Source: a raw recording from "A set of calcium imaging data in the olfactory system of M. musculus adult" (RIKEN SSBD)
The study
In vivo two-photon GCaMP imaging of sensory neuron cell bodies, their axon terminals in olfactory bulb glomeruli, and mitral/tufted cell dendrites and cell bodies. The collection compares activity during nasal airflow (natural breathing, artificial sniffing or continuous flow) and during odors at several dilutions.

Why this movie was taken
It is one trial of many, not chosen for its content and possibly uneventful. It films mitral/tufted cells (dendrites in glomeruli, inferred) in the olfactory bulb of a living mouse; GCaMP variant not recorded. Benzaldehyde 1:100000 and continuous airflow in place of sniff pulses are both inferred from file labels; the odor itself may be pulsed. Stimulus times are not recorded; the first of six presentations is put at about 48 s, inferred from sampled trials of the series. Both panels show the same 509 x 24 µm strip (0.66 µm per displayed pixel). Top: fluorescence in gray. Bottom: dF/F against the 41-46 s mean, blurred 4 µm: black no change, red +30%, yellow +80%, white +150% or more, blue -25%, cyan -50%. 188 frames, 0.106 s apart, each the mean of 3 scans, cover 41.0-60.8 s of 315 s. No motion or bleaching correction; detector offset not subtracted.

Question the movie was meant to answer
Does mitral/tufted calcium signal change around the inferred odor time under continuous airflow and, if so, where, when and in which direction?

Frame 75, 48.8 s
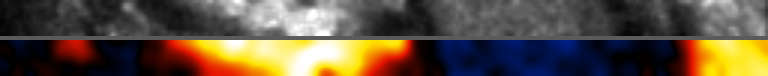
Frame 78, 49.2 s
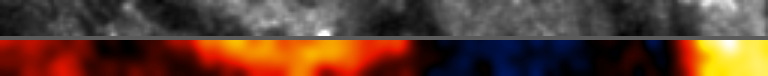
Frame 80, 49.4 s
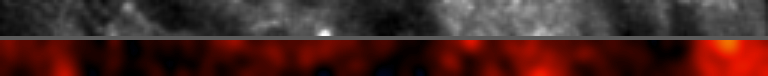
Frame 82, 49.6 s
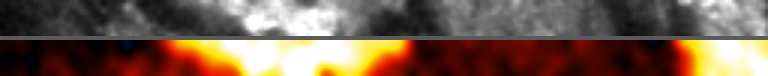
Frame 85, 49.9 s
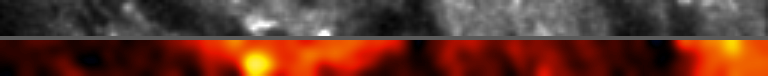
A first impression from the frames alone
One compact structure in each excited territory barely joins the first burst, is recruited in the second, and then outlasts the tufts. Frames: at 48.8 s the elongated structure lies at the weak edge of the active area. At 49.5 s it leads its surroundings, and it stays near +100% at 49.9 s. It is still bright at 50.2-52.0 s, when most tufts are near +10-20%. The border spot of the near-end group behaves in a similar way: the active area does not clearly reach it at 48.8 s, extends to it at 49.6 s, and leaves it locally near +40% at 50.2 s and faintly raised at 51.4-52.2 s. The notes treat the two separately and do not compare them. Inference: one cell or thick dendrite per glomerulus may switch from skipping the first burst to sustained firing, so output passes from brief tuft-wide bursts to a few persistent cells. Facilitation, or escape from strong initial inhibition, could do this. Juxtaglomerular tufted cells are known to differ in latency and firing mode from mitral cells, but cell identity is not shown here.

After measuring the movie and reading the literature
Two small bulb structures join late and persist
In one odor trial, two of two long-lasting compact structures at the edges of responding regions of a mouse's olfactory bulb added little or no signal of their own to the first burst of activity, joined the second 0.7 s later, and stayed active for one to two seconds after their surroundings had mostly gone quiet; whether this repeats is untested.

The test that matters most, repetition over the other five odor presentations, could not be run: this clip holds one presentation and no other movie was offered. What follows is one event in each of two structures.

When the response begins, two regions light up in brief bursts at about 48.9 and 49.6 s. A search of the strip for patches that both grow in the second burst and persist finds two, one beside each region.

The elongated structure is the secure one. In the first burst its head reaches 30.6 units, like pixels of the same burst-1 level (28.9), with the same time course. In the second its peak doubles while those pixels grow by 23%, and for two seconds it averages 37% of its peak against their 8%. None of 284 placebo windows matches its second-burst growth, its late signal or its early lead. The spot likewise exceeds all 193 of its placebos in growth and persistence, but it does not lead its tuft.

Several results limit this. The independent spatial test leaves a small positive first-burst signal in the elongated structure, above 3 noise SD in two frames, so 'silent' is too strong: up to about 20% of the later response is possible. For the spot that test failed its own control, and its placebos are poorly matched in brightness. The stalk grows by only 42%. A third of the bright tuft pixels clip, so their growth is underestimated; unclipped head pixels still grow 2.2-fold. Seven other patches are recruited late without lasting.

Could the processing create it? Averaging three scans and smoothing blur timing within 0.1 s, so the one-frame lead is soft, but they cannot create a 0.7 s difference or a 2 s tail. Lateral shifts stay within 0.4 pixel; axial motion is not measured. The thin strip cuts off the spot. The excerpt removes all replicates.

The best reading is a juxtaglomerular or superficial tufted cell, or thick dendrite, weakly engaged at first. Identity is inferred. The renewed rise at 50.4 s favours ongoing activity over slow clearance alone. The central glomerulus dips only in the first burst, which permits escape from inhibition but does not show it; threshold or facilitation fit equally. A handover of bulb output is not supported.

The nearest paper opened, PMC6597857, shows sister superficial tufted cells differing in latency and duration. What remains new is the sequence within one response: nearly absent, recruited, persistent. The source paper was not found.

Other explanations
1. Spike or dendritic calcium threshold, 0.4; a form of the main explanation. A modest rise in drive (matched pixels 1.23) gives a large local response.
2. Slow calcium clearance in a soma, 0.3 as a contributor to persistence. For: soma-sized head. Against: faster decay just after burst 2, then a renewed rise; does not explain the small burst-1 signal.
3. Single-trial accident, 0.2. Against: two structures together; neither has a comparable event elsewhere in the 20 s. No replicate.
4. OFF response to odor offset, 0.1. For: juxtaglomerular OFF cells are described. Against: surrounding tufts burst at the same moment. Odor times unknown.
5. Belonging to another glomerulus, 0.1. For: the spot's third rise (50.2 s) comes before the elongated one's (50.4-50.5 s). Against: burst 2 coincides with local tufts.
6. Shift or focus change, 0.04. Against: landmarks steady and shifts at most 0.4 px; stalk visible at baseline. Axial motion not measured.
7. Neuropil spread, clipping or display scaling, 0.04. Against: placebo windows, and unclipped head pixels at ratio 2.2.

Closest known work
Nearest opened: PMC6597857 (passages). Two-photon GCaMP6f; sister superficial tufted cells of one glomerulus differ in onset latency (SD about 45 ms), time to peak (about 123 ms) and duration. Same: cell-to-glomerulus timing diversity in vivo. Differs: inhalation-triggered averages pooled over inhalations, with artificial inhalation. Left as new: a structure nearly absent from one burst and outlasting its tuft after the next, under inferred continuous flow, in one trial.

PMC8059884 (opened, passages): glutamate onto M/T tufts, and tuft calcium, can facilitate, adapt or be tonic over inhalations; external tufted drive offered as a cause. Differs: whole-glomerulus signals.

PMC5890244 (opened, passages): sister M/T cells are temporally diverse, benzaldehyde among the M72 ligands. Differs: spikes, first sniff only.

PMC3578271 (opened, passages): juxtaglomerular ON, OFF and inhibited cells near the border. Differs: the passages read do not compare successive bursts.

PMC6397951 (opened, one passage): glomeruli with prolonged or slow-rising calcium.

PMC12044044, PMC7782477 (abstract openings only): tufted amplification and parallel-output mechanisms.

PMC3727451 (not in the open collection; title seen): biphasic inhibition then excitation in external tufted cells.

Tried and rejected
- Neuropil spread as cause of the burst-2 and late signal: rejected by matched pixels, spatial template (elongated only) and placebo windows.
- Clipping as cause of the late recruitment: rejected with unclipped head pixels.
- Lateral movement: rejected.
- Pure slow decay: insufficient.
- Complete silence in burst 1: not established; up to about 20% remains possible.
- Spatial template for the spot: failed its control.
- Lead of the spot over its tuft: not found.
- Late recruitment as unique to these two: rejected; only its combination with persistence is.
- Common clock for the two: not supported; third rises about 0.2 s apart.

